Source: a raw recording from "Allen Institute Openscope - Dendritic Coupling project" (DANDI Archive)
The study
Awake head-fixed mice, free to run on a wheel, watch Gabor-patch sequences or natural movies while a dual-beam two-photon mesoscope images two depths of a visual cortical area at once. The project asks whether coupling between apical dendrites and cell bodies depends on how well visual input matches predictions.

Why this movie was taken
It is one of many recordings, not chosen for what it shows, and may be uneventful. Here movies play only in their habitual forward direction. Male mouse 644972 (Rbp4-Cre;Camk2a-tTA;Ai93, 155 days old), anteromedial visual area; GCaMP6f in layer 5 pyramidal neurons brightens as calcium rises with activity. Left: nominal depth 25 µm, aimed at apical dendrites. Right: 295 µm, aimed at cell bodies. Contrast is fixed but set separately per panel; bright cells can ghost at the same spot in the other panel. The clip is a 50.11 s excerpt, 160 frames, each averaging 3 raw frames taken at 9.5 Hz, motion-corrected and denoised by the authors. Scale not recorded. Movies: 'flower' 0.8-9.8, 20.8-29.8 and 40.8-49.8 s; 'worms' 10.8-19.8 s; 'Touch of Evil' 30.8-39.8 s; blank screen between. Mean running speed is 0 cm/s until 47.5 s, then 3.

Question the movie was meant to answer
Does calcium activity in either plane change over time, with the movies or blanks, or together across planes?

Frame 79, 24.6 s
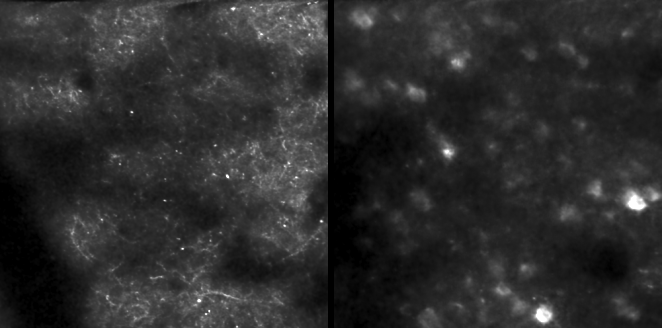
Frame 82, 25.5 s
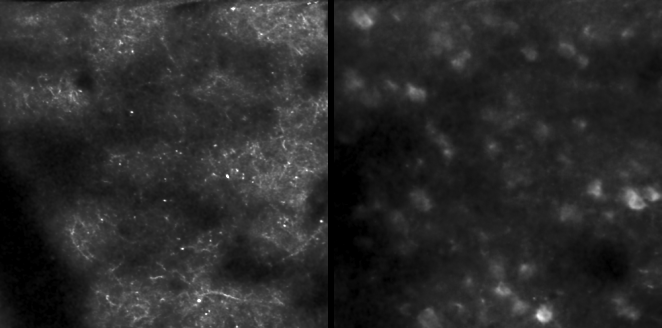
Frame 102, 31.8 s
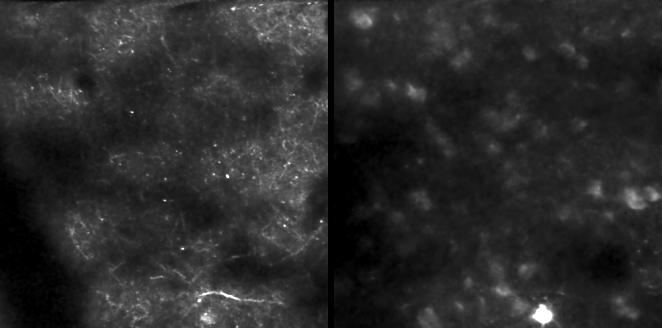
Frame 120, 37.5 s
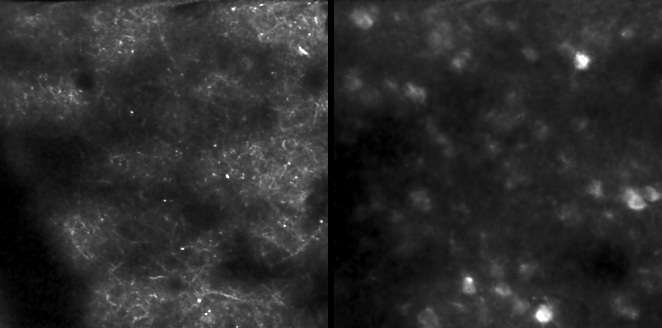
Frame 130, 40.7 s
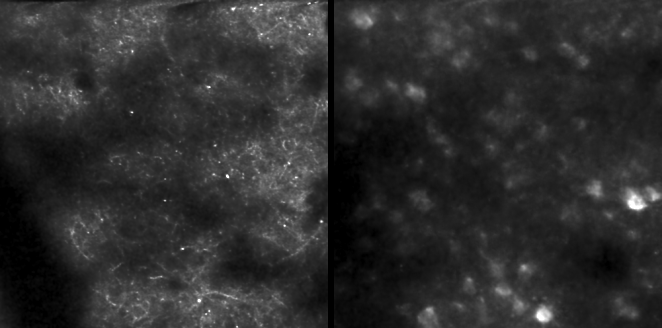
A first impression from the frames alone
The same soma fires with and without its candidate apical branch, and the branch always dims first. Seen: soma and branch surge together at 27.7, 31.5 and 49.2 s. At 24.6 s the soma jumps about as brightly as at 27.7 s, and at 37.5 s it rises again, with the branch near rest both times. After 31.5 and 49.2 s the branch returns to resting glow while the soma is still bright. Before 49.2 s the soma climbs from 48.2 s and the branch joins only at the final jump. Known: somatic events in V1 layer 5 often fade before the distal tuft, and distal calcium favours high-frequency spikes (PMC6974354). Inference: a switch-like gate, such as spike frequency, tuft depolarisation or local inhibition, decides whether the branch joins. Somatic brightness alone does not predict it, although display saturation hides the tallest somatic peaks.

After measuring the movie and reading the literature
A cell body fires without its likely branch
In one awake mouse, a deep nerve cell body in a visual area lit up brightly six times in 50 seconds, and the surface branch that probably belongs to it joined four times and missed two, although both missed events were brighter at the cell body than two that it joined.

A layer 5 pyramidal neuron can fire without much calcium entering its distal tuft. This movie probably shows that in area AM, for one soma and one branch.

Two needed tests first. No trunk could be traced, so common identity is inferred. And when both largest events are dropped, this soma falls from 1st to 4th of 33 deep sites as the branch's best partner. The pairing therefore rests on 31.5 s, 49.2 s and one surge in another movie.

The observation itself holds. Of 6 large somatic rises the branch joins 4 and misses 2. The missed events (24.6 s, +768; 37.8 s, +823) are larger than two joined ones (27.7 s, +532; 29.0 s, +457), yet the branch changes by 6 and -2 against 111 and 61. Pixels never saturated in these frames give the same order: 160 and 139 against 107 and 79. The missed events also rise fastest within a frame. The soma's footprint is unchanged (r 0.93-0.98), and focus and position are steady.

Two corrections: brightness at 33.1-34.7 s is largely a second process over the soma, and brightenings in the branch outline at 4.4 and 16.4 s are crossing dendrites.

For common identity, the branch follows the soma's rise at zero lag (r 0.85; shift maximum 0.34). Five days later the same soma is found; the branch joins 1 of 4 events clearly, 1 weakly, misses an equally bright one, and 1 is unclear. Identity stands at about 78%.

The 'switch-like gate' is only partly supported. Somatic size or steepness does not predict whether the branch joins, on two misses. Yet when it joins, its rise is graded (61 to 226) in step with the soma. Spike frequency, tuft depolarisation and inhibition are untested. The branch dims first in 3 of 3 events (half-decay 0.20-0.44 s), but slower somatic kinetics are known.

Could processing produce this? Averaging and denoising could hide a weak branch rise, but brief events of neighbouring dendrites survive. The excerpt holds few events, and saturation makes the two tallest somatic peaks extrapolations, which the main comparison does not use.

The precedent is close. PMC6974354 reports in V1 that about 40% of somatic events do not reach the tuft, that small ones fail most, that some large ones fail too, and suggests active inhibition along the trunk. The record reports no such result. What is left as new is a simultaneous example in AM that recurs five days later. Whole-session traces at matched somatic size, with a traced trunk, would decide whether a gate exists.

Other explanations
1. Branch and soma are different, often co-active neurons: about 20%. For: no tracing; two misses; soma only 4th of 33 sites once both large events are dropped. Against: r 0.85 at zero lag against a shift maximum of 0.34; 1st when either large event is dropped; all clear branch events in both movies fall at surges of this soma.
2. The soma spot is two cells and the branchless events are the other one's: about 7%. For: a second overlapping process is active at 29.9, 33.1 and 34.7 s. Against: its share is small at 24.6 and 37.8 s, and the footprint matches 27.7 s at r 0.93-0.98.
3. Denoising, averaging or detection limits hid a weak branch rise: about 10%, overlapping the main explanation, since a weak rise is still attenuation. For: the authors denoised (method not named in the record) and frames average 0.3 s. Against: one-frame dendrite events at 4.4 and 16.4 s survive.
4. Bleed between planes makes the paired events: under 3%. The soma's ghost lies at about (209, 319), apart from the branch and differently shaped.
5. Movement or focus: under 3%. Shifts at most 0.1 px; tuft similarity near its median at both misses; mean speed 0.

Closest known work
Nearest, PMC6974354 (opened, passages read). Same: layer 5 pyramidal cells in awake mouse visual cortex, soma and tuft; about 40% (39% estimated) of somatic events undetected in the tuft while almost all tuft events are seen in the soma; small events fail most, yet 'relatively large calcium transients in soma and proximal trunk' also fail distally, taken to suggest active inhibition along the trunk; slower rise and decay in the soma. Differs: V1 not AM, GCaMP6s mainly, identified neurons, semi-simultaneous planes 170 µm apart, no same-pair repeat across days in the passages read. Left as new: one simultaneous example in AM, seen again five days later.
PMC10860604 (opened, passages read): OpenScope V1 study, compartments in different neurons; discusses Beaulieu-Laroche 2019 and Kerlin 2019 (neither opened).
PMC13537764 (opened, passages read): frontal cortex L5 tufts and somata imaged in alternating sessions; not paired events.
PMC4358988 (abstract only): V1 L5 model of bursting by coincident input; a possible mechanism.
PMC10192216 (abstract only): earlier OpenScope data descriptor.

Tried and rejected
Whole-outline branch trace: contaminated by crossing dendrites at 4.4 and 16.4 s; replaced by the central stretch. Raw soma-core trace: saturates and mixes in a second process; replaced by saturation-aware factorisation, then checked on common unsaturated pixels. The soma's ghost as an unsaturated soma readout: rejected, its ratio to the soma is inconsistent (about 1% at 24.6 s, 8% at 29.0 s). First branch mask in the second movie: misaligned; replaced by a mask drawn on frame 12, circular for that frame but not for 19, 107 and 145. Resting-structure mask there: too noisy. Pairing test without both large events: went against the pairing. Automated pairing in other movies: often no better than the shifted null, so only stronger pairs were followed.

